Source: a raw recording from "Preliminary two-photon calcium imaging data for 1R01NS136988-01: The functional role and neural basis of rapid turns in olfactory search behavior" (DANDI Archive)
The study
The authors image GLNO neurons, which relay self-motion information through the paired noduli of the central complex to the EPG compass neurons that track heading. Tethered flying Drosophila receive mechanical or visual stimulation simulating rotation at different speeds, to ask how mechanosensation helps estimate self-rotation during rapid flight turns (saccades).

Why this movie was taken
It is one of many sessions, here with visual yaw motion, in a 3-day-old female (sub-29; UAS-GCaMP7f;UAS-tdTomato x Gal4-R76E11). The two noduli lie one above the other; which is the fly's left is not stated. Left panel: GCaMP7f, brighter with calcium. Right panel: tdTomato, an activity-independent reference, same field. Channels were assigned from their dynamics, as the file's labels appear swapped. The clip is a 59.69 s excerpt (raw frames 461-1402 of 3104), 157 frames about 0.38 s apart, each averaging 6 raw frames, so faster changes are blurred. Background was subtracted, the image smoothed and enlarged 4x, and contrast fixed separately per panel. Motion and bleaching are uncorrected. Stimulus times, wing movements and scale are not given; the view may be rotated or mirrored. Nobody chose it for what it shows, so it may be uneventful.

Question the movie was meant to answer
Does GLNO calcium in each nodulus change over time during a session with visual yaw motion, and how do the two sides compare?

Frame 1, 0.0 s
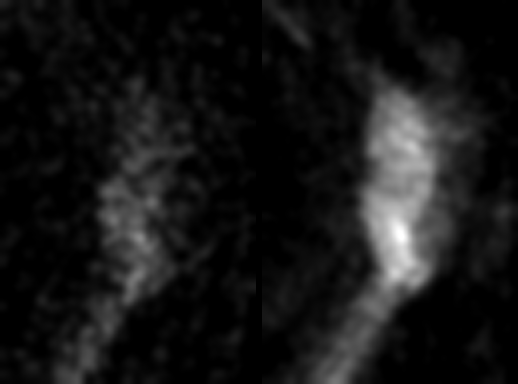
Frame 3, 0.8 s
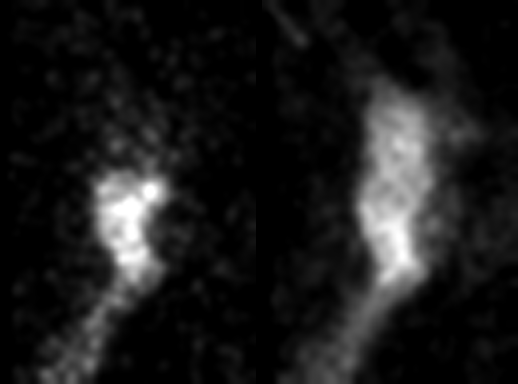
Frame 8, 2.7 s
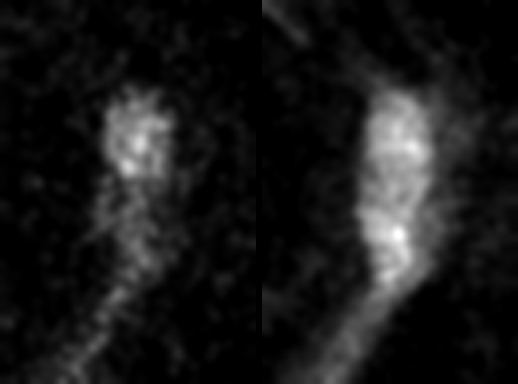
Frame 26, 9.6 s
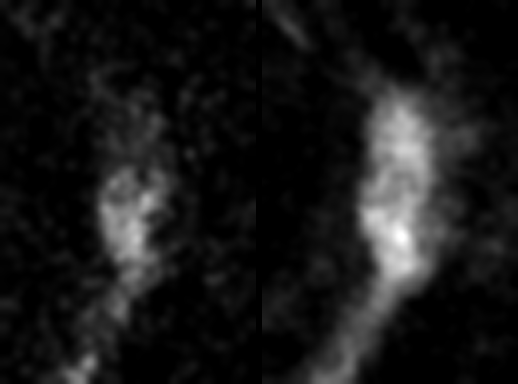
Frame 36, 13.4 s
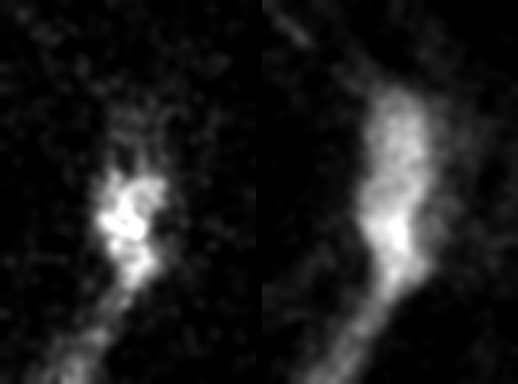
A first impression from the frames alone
GLNO activity alternates between the noduli on a regular cycle of about 12.6 s. Seen: upper-side periods start near 2.7, 15.7, 27.9, 40.2 and 53.6 s, and lower-side periods near 9.2, 21.4, 34.8, 47.4 and probably 58.9 s. Each side therefore returns every 12-13 s without obvious drift, and tdTomato does not alternate comparably. From my earlier summary: another session of this fly and a clip from another fly showed a similar period and nearly the same phase from recording start. Inference: an external yaw programme sets the rhythm, either through vision or through turns the fly makes in response. The background gives no stimulus times, so this recovers hidden stimulus structure from calcium alone. The period is near that of sin(0.5 t), about 12.57 s, which may be coincidence.

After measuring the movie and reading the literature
Fly turning-signal cells swap sides every 12.6 seconds
In one tethered flying fly, the left and right groups of brain cells thought to report turning took turns being active about every 12.6 seconds in both recordings examined, probably because a repeating visual stimulus set the pace, although no record of that stimulus was available.

GLNO neurons supply the PEN neurons that shift the fly's compass (connectome), and PEN calcium in the noduli already reflects rotational velocity in walking flies. A left-right swap in GLNO is therefore expected when rotation reverses. The question is whether the swap reveals an external clock.

What cannot be settled comes first: no stimulus times, yaw velocity, wingbeat, darkness control or full recording was available. The rhythm is seen; its cause is inferred.

The rhythm is real in the main clip. The noduli are anticorrelated (r=-0.68) and the side index fits a 12.70 s sine with R2 0.70, range 12.47-12.92 s. No surrogate matched it at the fixed period. An extra lower-side bout near 56 s breaks the pattern. tdTomato alternates at about 11% of the slope, as bleed-through would; shifts are below one raw pixel, although the vertical shift correlates 0.51 with the index. Frame averaging would suppress an aliased fast signal to about 3%. The excerpt holds under five cycles.

A cycle near 12.6 s occurs in 3 of 6 clips: both sessions of this fly, and one of another fly, 165, more weakly and about 35 degrees later. Clip 158 alternates at 6.29 s. Clip 147, also visual yaw, and mechanosensory 142 lack it, though small cycles would have been missed there.

The evidence for an external clock is one pair of sessions from one fly. Their excerpts begin 29 and 104 s into separate recordings, yet at 12.566 s they peak at 300 and 306 degrees of recording time. Only 2-5% of artificial offsets fit as well. The match weakens if the period is 12.4 or 12.8 s. Clip 165 is no better locked to 168 than 22% of offsets. Periods near 4pi and 2pi seconds suit sinusoids at 0.5 and 1 rad/s, and the record mentions different simulated speeds, but I noticed the second after seeing the spectra.

I therefore judge an external yaw programme likely (75%) for this fly, the exact sinusoid uncertain, and a self-generated rhythm possible (20%). Calcium alone cannot separate visual drive from the fly's own turns.

Summed activity also has a 3.14 s component in 168, 169 and 158, the fourth harmonic in this fly. My earlier claim of a common phase across flies fails when all six clips count (p=0.09).

No publication from this dataset was found. The finding is most likely the expected GLNO response to a reversing stimulus; what is new is modest.

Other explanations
1. Turning rhythm generated by the fly (about 20%). For: extra bout in 168, irregular start of 169, 35 deg offset in 165, irregular alternation in 147 and 142. Against: 168/169 phase match on the recording clock (about 2-5% by chance, one pair) and stability over thirds in 168. Needed test, not runnable: stimulus log, darkness.
2. External clock with another waveform, such as steps and pauses (about 30%, within the external-clock 75%). For: D is near square with a third harmonic. Not excluded.
3. GLNO alternating at a fraction of a faster stimulus rate (<5%). For: summed GCaMP has a component at 3.14 s in 168, 169 and 158 (surrogate p 0.004-0.007 under AR(2)). Against: it is simply a fourth harmonic of 12.57 s; it is not significant in 165 (p=0.11), 147 or 142.
4. Motion, crosstalk, averaging, bleaching (<2%): small shifts, 11% tdTomato slope, alias gain 3.3% or less.
5. Chance regularity (<2% for 168 and 169; not negligible for 165. A free-period dwell shuffle gives 147's 9.5 s cycle the same p=0.032 as 165's).

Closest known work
Nearest: PMC5440168 (opened, passages). P-EN calcium in the paired noduli correlates with rotational velocity in walking flies in darkness. Same: paired noduli, left/right turn logic. Differs: P-EN is GLNO's target; walking; no 12.6 s cycle in the passages read.
PMC10175609 (opened, passages): locust columnar nodulus neurons tuned to simulated yaw direction; proposes GLNO/TN as turn-direction input. Different species and cells.
PMC9477501 (opened, passages): connectome, GLNO input to PEN; anatomy.
PMC6283239 (opened, passages): R76E11 image of the NO1 input neuron; anatomy.
PMC10522332 (opened, passages): optomotor turning of walking flies can reverse during lasting high-contrast motion; no GLNO.
PMC7793622, PMC11703117: abstract openings only.
Left as new: GLNO imaged in flight with a regular alternation in 3 of 6 clips. No direct GLNO imaging appeared in the passages I read; the ten searches cover titles and abstracts of openly licensed papers only.

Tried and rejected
Withdrawn from the first draft: that the 3.14 s component shares a clock phase across flies. Its p of about 0.01 used four selected clips; over all six p=0.09. Also rejected: a 12.6 s rhythm general to all flies (absent in 158, 147, 142); a clock lock of 165 to 168 (22% of offsets as good); motion, saturation, repeated frames and aliasing as causes. Not testable: stimulus, yaw velocity, wingbeat, darkness, all 3104 raw frames.

